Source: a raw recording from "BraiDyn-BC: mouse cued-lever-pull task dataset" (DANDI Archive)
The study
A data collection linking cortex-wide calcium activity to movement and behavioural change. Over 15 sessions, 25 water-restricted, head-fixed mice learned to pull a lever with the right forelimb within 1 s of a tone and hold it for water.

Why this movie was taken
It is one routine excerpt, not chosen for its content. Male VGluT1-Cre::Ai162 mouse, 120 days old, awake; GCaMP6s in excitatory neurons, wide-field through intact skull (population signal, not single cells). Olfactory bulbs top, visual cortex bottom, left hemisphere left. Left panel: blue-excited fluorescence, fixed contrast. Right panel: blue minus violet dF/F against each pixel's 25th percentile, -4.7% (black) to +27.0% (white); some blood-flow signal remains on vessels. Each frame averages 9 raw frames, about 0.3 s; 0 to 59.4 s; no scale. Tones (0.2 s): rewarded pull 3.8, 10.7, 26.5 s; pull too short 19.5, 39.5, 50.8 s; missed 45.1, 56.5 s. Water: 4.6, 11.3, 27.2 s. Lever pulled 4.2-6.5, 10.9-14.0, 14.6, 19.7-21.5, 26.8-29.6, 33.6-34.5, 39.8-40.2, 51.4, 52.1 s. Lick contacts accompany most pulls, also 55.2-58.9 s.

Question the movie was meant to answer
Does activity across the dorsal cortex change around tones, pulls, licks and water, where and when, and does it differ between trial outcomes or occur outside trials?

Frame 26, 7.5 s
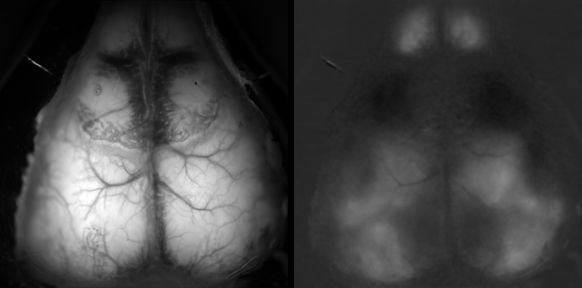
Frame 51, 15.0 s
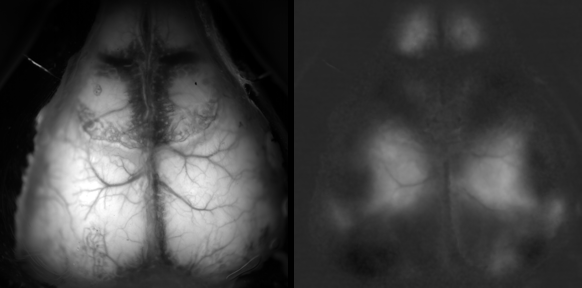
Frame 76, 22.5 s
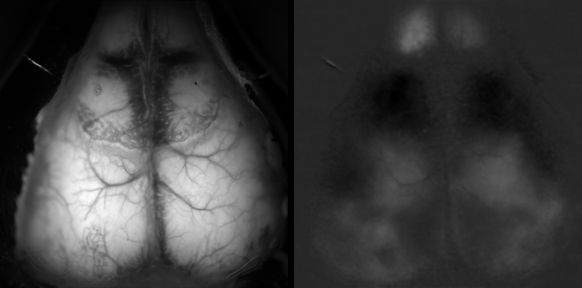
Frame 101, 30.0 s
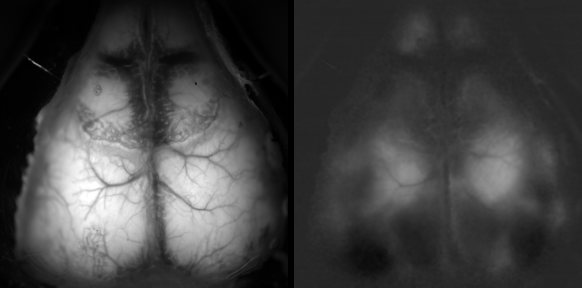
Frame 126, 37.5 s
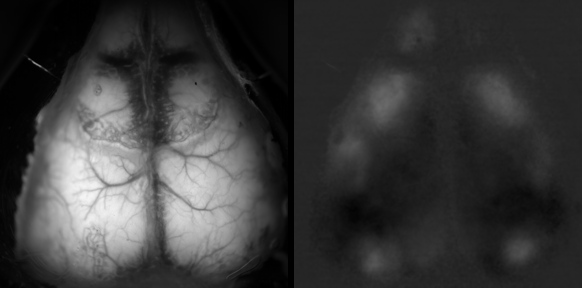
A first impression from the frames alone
The midline vessel signal nearly follows lever holding and switches off within about 0.3 s, but is absent during the equally strong body-load state later. The sinus and side branch are bright in sampled frames during or just after sustained pulls (4.8, 6.6, 11.7, 13.5, 20.1, 27.0, 28.8, 33.9, 40.2 s) and dark or faint soon after release (7.5, 15.0, 21.9, 30.3, 35.4 s). After the short pull it is bright at 40.2 s and dark at 40.5 s. It stays dark during the large unprompted surges (46.8, 48.3, 50.1 s), during licking without a pull (55.2-57.6 s), and at 52.5-54.3 s, although body load there equals its maximum. Neither neural surge size, licking alone nor load alone therefore explains it. The rapid offset is faster than a typical cortical blood-flow response, so I infer small brain displacement or a venous-pressure change from bracing on the lever. It could contaminate the broad bilateral rise seen at the same times. The brief pulls at 51.4 and 52.1 s are not themselves sampled in the sheets.

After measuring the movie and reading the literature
Midline brain vein pales when mice pull
In one mouse on two training days, the big vein along the top of the brain let more light through within a few tenths of a second of nearly every lever pull and darkened again within about a second of release; the same change was seen less reliably in three other mice.

Limits first: violet was only inferred, pressure, oxygenation and pull force were not recorded, and a narrowing of the vessel was not shown.

The large vein along the top of the brain, with its branches, becomes paler in 6 of 6 pulls of at least 0.3 s in this clip and in 8 of 9 in the same mouse a day later. The change comes within a few tenths of a second of pull onset, peaks at 8-13% at the node, sags to about half during holds and is back 0.3-0.9 s after release. After the short pull at 39.8 s it drops from 12.6 to 0.8% in 0.6 s. It is absent in five frames of huge posterior activity and while the mouth touches the spout without a pull. One correction to the first reader: a weak rise of up to 3% surrounds the two very short pulls at 51-52 s.

The change is present in blue light alone and in the inferred violet, runs along the dark vessel and has one sign. Tissue beside it moves about 0.01 pixel, and image gradients explain 0.5% of the pattern. So in-plane displacement, half of the reader's inference, is not supported. The vessel absorbs less light, most simply because it holds less blood. That step, and any role of bracing or pressure, is inference.

How general is it? In three other mice it passes threshold in 3 of 7, 4 of 12 and 8 of 14 pulls; in all task clips in 29 of 48. At rest in the same mouse it is weak: 2 of 3 by inferred violet but 0 of 3 in blue. Tight coupling to the lever is therefore a statement about one mouse. I considered that contact with the spout is also needed. The pooled comparison favours this, but nearly all contact-free pulls come from one mouse, and within that mouse the difference disappears. I dropped it.

Does it contaminate the broad cortical rise? Mostly not: the inferred violet change is under 1% some 15-20 pixels away on the unbranched side and up to 2% on the other, against a corrected rise of 2-7%. Areas next to the midline are at risk.

The passages I read of the data paper do not mention it. The nearest known result is a fast haemoglobin fall in midline draining and meningeal veins when mice start to run (PMC11931294); dural constriction in running is also known (PMC4181491). What remains is a forelimb-pull case with rapid release: a new example of a known kind. Raw violet with pull force, then intracranial pressure, would decide the cause.

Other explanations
1. In-plane brain displacement (the reader's first option): about 5%. Tissue beside the sinus shifts about 0.01 px in pulls, below the 0.1 px reached without pulls; gradients explain 0.5% of the change map, blur 5%, an inverse-brightness pattern 42%. The data were already rigidly motion-corrected; axial motion or tilt is not fully excluded.
2. Neuronal light scattered onto the vessel: under 5% as main cause. Larger surges leave the sinus dark. It may contribute to the corrected panel at 52-54 s.
3. Ordinary activity-driven blood flow: about 5%. Against: fast onset and sign. It may explain the sag in holds.
4. Imperfect one-to-one violet subtraction: surely explains why a blood signal survives in the corrected panel, not the blood signal itself.
5. Mouth contact as driver or co-driver: unresolved. For: frames with pull plus contact vs pull without, 6.4 vs 0.5% (GC129), 4.2 vs 0.3% (GC122), 3.4 vs 1.4% (GC60). Against: duration-limited comparison within GC129 is 3.2% (n 3) vs 2.1% (n 8), p 0.38; GC60 has n 1 without contact; 2/3 contact-free rest pulls rise; contact alone does nothing in the main clip, though 2 GC60 frames next to pulls show 3%.
6. Pull duration or effort: duration correlates with peak in main (rho 0.69), day 9 (0.90) and GC60 (0.89), not clearly in GC129 (0.41, p 0.13) or GC122 (0.13).
7. Body load: r -0.02 to 0.57, too coarse to dismiss.

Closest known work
Nearest: PMC11931294 (Eyre 2025, opened in part). Awake head-fixed mice, 2343 locomotion events: fast fall of total haemoglobin in large midline draining veins and in meningeal veins, independent of locomotion size; one example shows narrowing. Same: fast apparent blood loss in midline veins with movement. Differs: running, haemoglobin measured directly; no lever pull or release timing.
PMC4181491 (Gao and Drew abstract 2014, opened): most dural vessels constrict about 11% in running while pial vessels dilate. Differs: two-photon diameters of small vessels.
PMC12119086 (2025, opened in passages): GFP controls show apparent activity at locomotion onset, and the authors suspect a separate sagittal-sinus contribution. Differs: neurons by two-photon, no lever.
Left as new: the same kind of signal with a forelimb pull, its return within 0.3-0.9 s of release, and its absence in large cortical surges, in one mouse.

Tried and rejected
- Registration of each hemisphere and of the fixed bright scratch: no pull-locked shift that could explain it.
- Gradient and blur regression: negligible.
- Vessel width: 1-3% change, not convincing.
- Mouth contact as a requirement: pooled test positive, within-mouse test negative; dropped.
- Posterior confluence as a readout: 15-23% rises, but dim, edge-near and damped pixels; not used in averages.
- Broad contamination: implied violet is under 1% about 15-20 px from the sinus on the side without the large left branch, where the corrected rise is about 2-7%; on the branched side it stays up to 2%. So it does not explain the broad rise, but midline areas are at risk.
- Could projection, averaging or excerpting create it? Averaging 9 raw frames limits timing to 0.3 s and blurs offset. The one-to-one subtraction and dim-pixel damping can change size on dark vessels. But blue alone shows it in 6/6 main-clip pulls, so the subtraction did not create it. The 60 s excerpts limit the number of pulls.
- Searches on abdomen-linked brain motion and pressure in running mice found no directly relevant open paper.

